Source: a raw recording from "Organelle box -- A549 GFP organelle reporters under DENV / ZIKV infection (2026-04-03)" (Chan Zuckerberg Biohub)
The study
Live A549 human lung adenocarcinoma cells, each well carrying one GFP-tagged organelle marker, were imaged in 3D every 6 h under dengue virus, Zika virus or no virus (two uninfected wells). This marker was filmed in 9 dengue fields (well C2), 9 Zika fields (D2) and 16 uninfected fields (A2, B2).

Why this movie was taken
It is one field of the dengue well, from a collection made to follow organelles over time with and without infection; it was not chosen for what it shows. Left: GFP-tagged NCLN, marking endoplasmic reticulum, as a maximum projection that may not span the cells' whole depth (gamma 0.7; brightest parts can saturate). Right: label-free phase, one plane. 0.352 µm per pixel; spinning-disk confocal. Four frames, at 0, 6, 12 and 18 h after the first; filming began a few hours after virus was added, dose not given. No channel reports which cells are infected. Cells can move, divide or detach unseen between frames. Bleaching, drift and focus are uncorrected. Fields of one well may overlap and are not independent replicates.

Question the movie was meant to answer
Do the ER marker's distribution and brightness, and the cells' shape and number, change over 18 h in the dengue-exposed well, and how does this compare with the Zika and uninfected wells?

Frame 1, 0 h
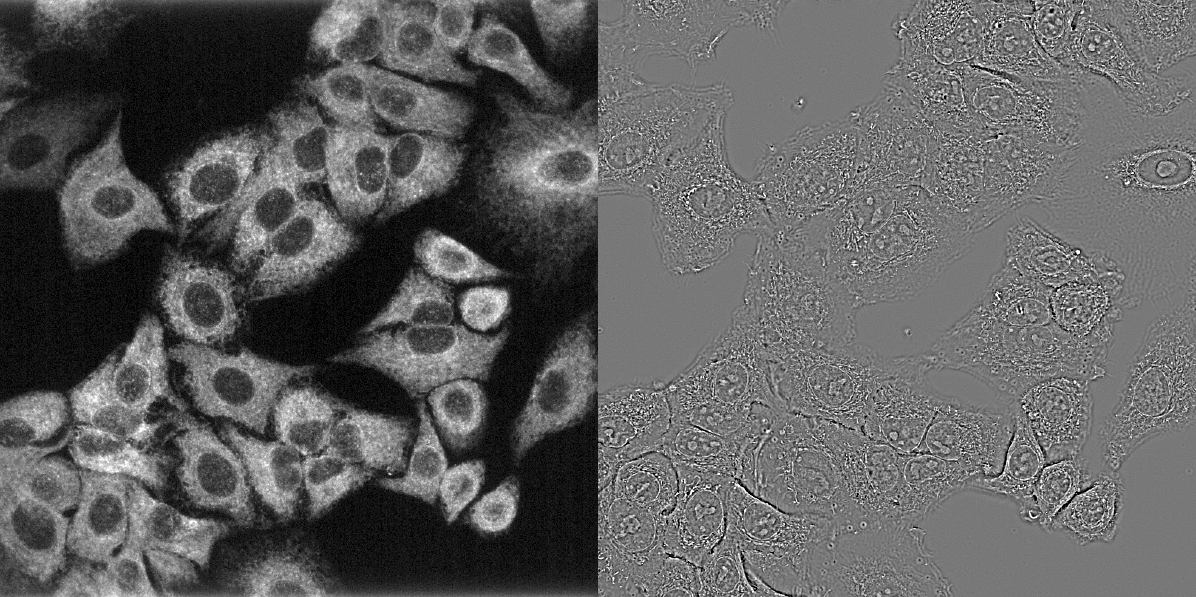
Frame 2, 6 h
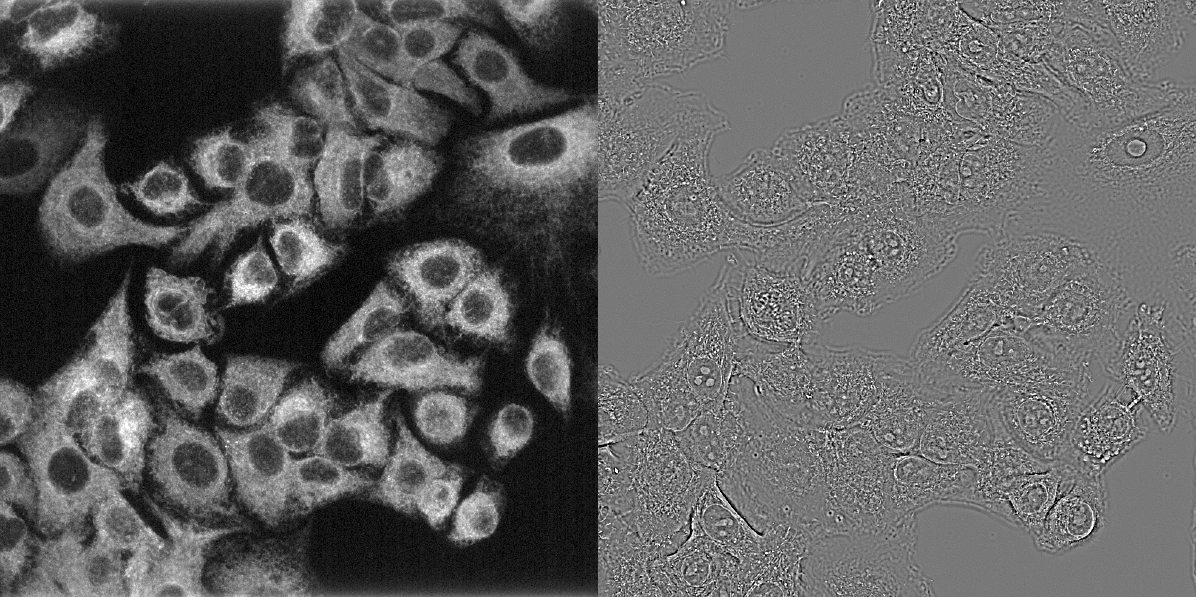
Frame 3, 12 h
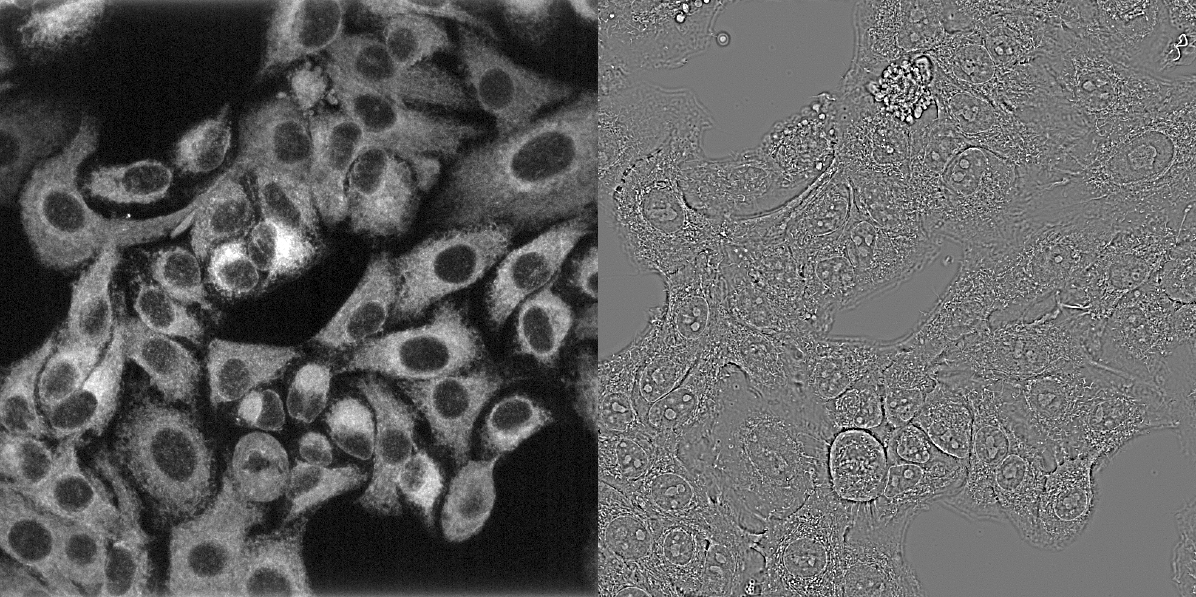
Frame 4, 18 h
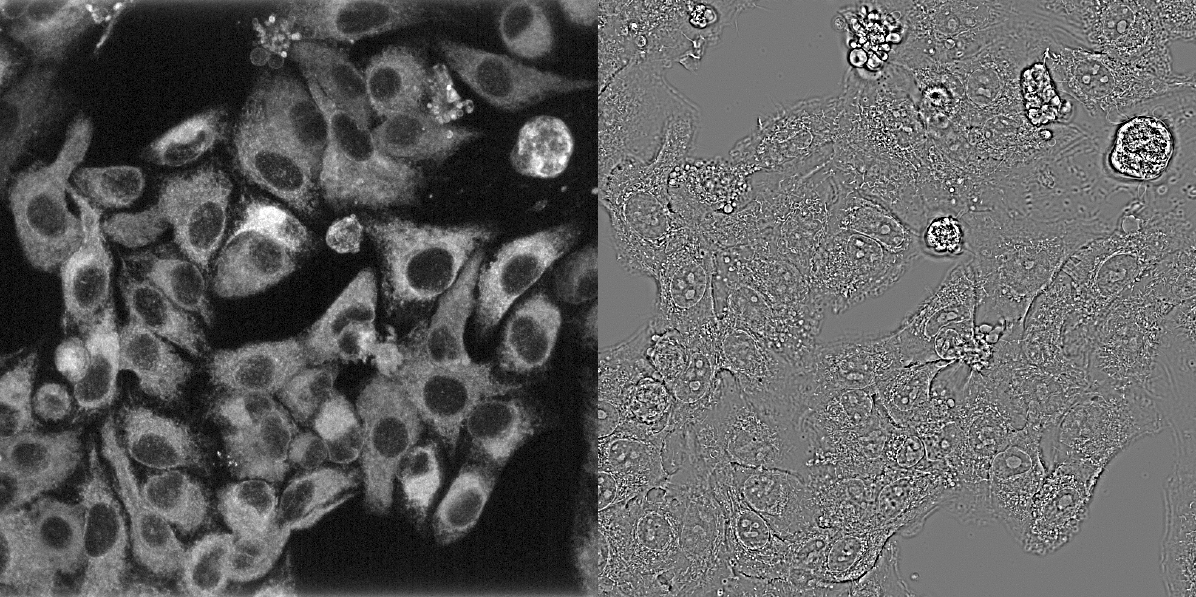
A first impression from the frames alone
Smooth, sharply bounded NCLN caps persist beside the nucleus in a local cluster of cells. At 12 h neighbouring cells pack NCLN into a dense cap that meets the nucleus at a sharp border, and the cap lacks the grain of normal ER. Several smooth patches remain at 18 h although the cells look less rounded in phase. Dengue and Zika are known to gather ER membranes beside the nucleus. A cluster of neighbours could reflect local virus spread, shared descent from one infected cell, or crowding. Loss of grain suggests tightly packed membrane or cisternae below the resolution limit, but thick cytoplasm in a projection could also blur the mesh.

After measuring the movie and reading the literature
ER marker packs beside nuclei in dengue-exposed cells
In two fields of one dengue-exposed well, some lung cells had gathered their endoplasmic reticulum into a dense, sharply edged body beside the nucleus by 12-18 h, rarely or never seen in three uninfected fields, which fits virus "replication compartments" already filmed with other ER markers; infection of these cells was not tested.

What could not be tested comes first: no channel shows which cells are infected, the raw stacks are not available, there is no stressed uninfected control, and each virus has one well. The infection explanation is therefore inferred.

What is seen is clear. In the main dengue field, four small neighbouring cells pack NCLN into one dense body beside the nucleus at 12 h, and two such bodies remain at about the same place at 18 h. They measure 56-118 µm² and are 2.9-4.9 times brighter than their surroundings. Four of six positions are smoother than the 5th percentile of equally bright uninfected ER; two are not.

In partly blinded thumbnails, 10 of 32 dengue candidates at 12-18 h were definite caps, against 0 of 32 dengue candidates at 0-6 h and 0 of 96 uninfected ones. An objective shape test on the same unselected candidates gave 10 of 32, 0 of 32 and 1 of 96, with thresholds set after the fact. Zika is weaker: two clear cells by eye, 1 of 16 thumbnails at 12-18 h, and 0 of 32 by the shape test. I therefore claim the enrichment for two fields of the dengue well and call Zika suggestive.

Several measurements went against an easy reading. Caps are no brighter or larger than bright uninfected ER. A crude count of smooth patches did not separate wells. Six of 96 uninfected thumbnails were borderline. A rounded uninfected cell is as smooth as a cap. What distinguishes caps is compact shape and contrast with depleted surroundings.

Maximum projection could contribute: many slices through thick cytoplasm raise intensity and blur mesh. It does not readily explain everything, since the tall mitotic-looking neighbour reads 0.35 against 0.56-0.68 and one cap persists in a flatter cell, but only the stacks would settle it.

The best explanation is a known one. PMC10754076 filmed host ER converging into perinuclear main replication compartments of 50-300 µm² in Zika-infected HeLa cells, rising from 16 h after infection, with viral proteins and dsRNA, and reports the same for dengue. PMC7708840 shows a dense ER crescent with Zika; PMC9640912 shows perinuclear ER signal rising during live dengue infection.

The four capped cells are closer together than chance (90 vs 285 px, p=0.00035), but the group was chosen because it was noticed, and three of the four are crowded. Spread, descent and crowding cannot be separated.

What remains new is small: NCLN-GFP reveals such bodies live in A549. Searches found no earlier NCLN report. Selective recruitment of the translocon is untested.

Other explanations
1) Cell rounding/thickness under maximum projection (about 0.08 as sole cause). A maximum over more slices can both raise intensity and smooth texture, so it could produce part of the look. For: some capped cells are small and compact; one round cell in DENV_3 reads 0.585 with CV 0.075, and one round uninfected cell is smooth (0.40, CV 0.049). Against: the mitotic-looking neighbour and the other round or tall spots measured read 0.02-0.44 (some of these points may miss the cytoplasm); a cap persists in a flatter cell. Raw stacks are needed.
2) Stress, pre-apoptotic ER collapse or a well effect (about 0.08). For: blebbing cells increase in the main field; one well per virus. Against: capped cells keep nucleoli and intact outlines; similar cells by eye in the Zika well. No stress control.
3) Ordinary eccentric juxtanuclear ER or crowding (about 0.04). For: 6 of 96 uninfected thumbnails borderline; 1 of 96 passes the shape test; 3 of 4 main cap cells are crowded. Against: capped cells also sit in sparse areas of DENV_3, and early dengue frames pass 0 of 32.
4) Cause of the cluster (spread, descent or crowding): cannot tell; proximity was measured post hoc only.
5) Bleaching or saturation: foreground falls similarly in infected and uninfected fields, and these cores are unsaturated; not the cause.

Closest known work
Nearest opened: PMC10754076. Live ER reporter in ZIKV-infected HeLa; ER clusters merge into bright perinuclear main replication compartments of 50-300 µm² with NS proteins and dsRNA; dengue reported, in a supplement not viewed. Same: form, place, size, live ER marker. Differs: HeLa, general ER reporter, antigen shown; here A549, NCLN, no antigen.
PMC7708840 (opened): STED in U87; ZIKV crescent of dense tubular ER overlapping dsRNA. Differs: fixed, super-resolved, ZIKV only.
PMC9640912 (opened): perinuclear ER signal rises over 20 h of live dengue infection, not in uninfected cells. Differs: intensity rather than a bounded cap in the passages read.
PMC6521869 (abstract only): EMC promotes NS4A/NS4B biogenesis and colocalises with the dengue replication organelle. Differs: EMC, not NCLN.
PMC7505659 (abstract only): Nicalin-TMEM147-NOMO in the multipass translocon; no virus.
What is left as new: only that NCLN-GFP shows these bodies live in A549. No paper on NCLN localisation in flavivirus infection was found, in openly licensed literature only.

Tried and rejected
Automated bright-and-smooth patch count: did not separate conditions, uninfected U1_5 scored high. At the strictest threshold, counts from 0 to 18 h were DENV_1 4 to 22, DENV_3 5 to 11, ZIKV_4 3 to 17, U2_3 11 to 9, U1_8 2 to 1, U1_5 18 to 15: a trend, not specific. Brightness and area as discriminators: rejected. Texture as a stand-alone discriminator: rejected, a rounded uninfected cell is equally smooth. Shape test for Zika: negative, 0 of 32. NCLN-flavivirus searches: nothing. Not possible here: cap height, lineage, antigen. Blinding was partial: I had seen the fields and recognised some thumbnails.

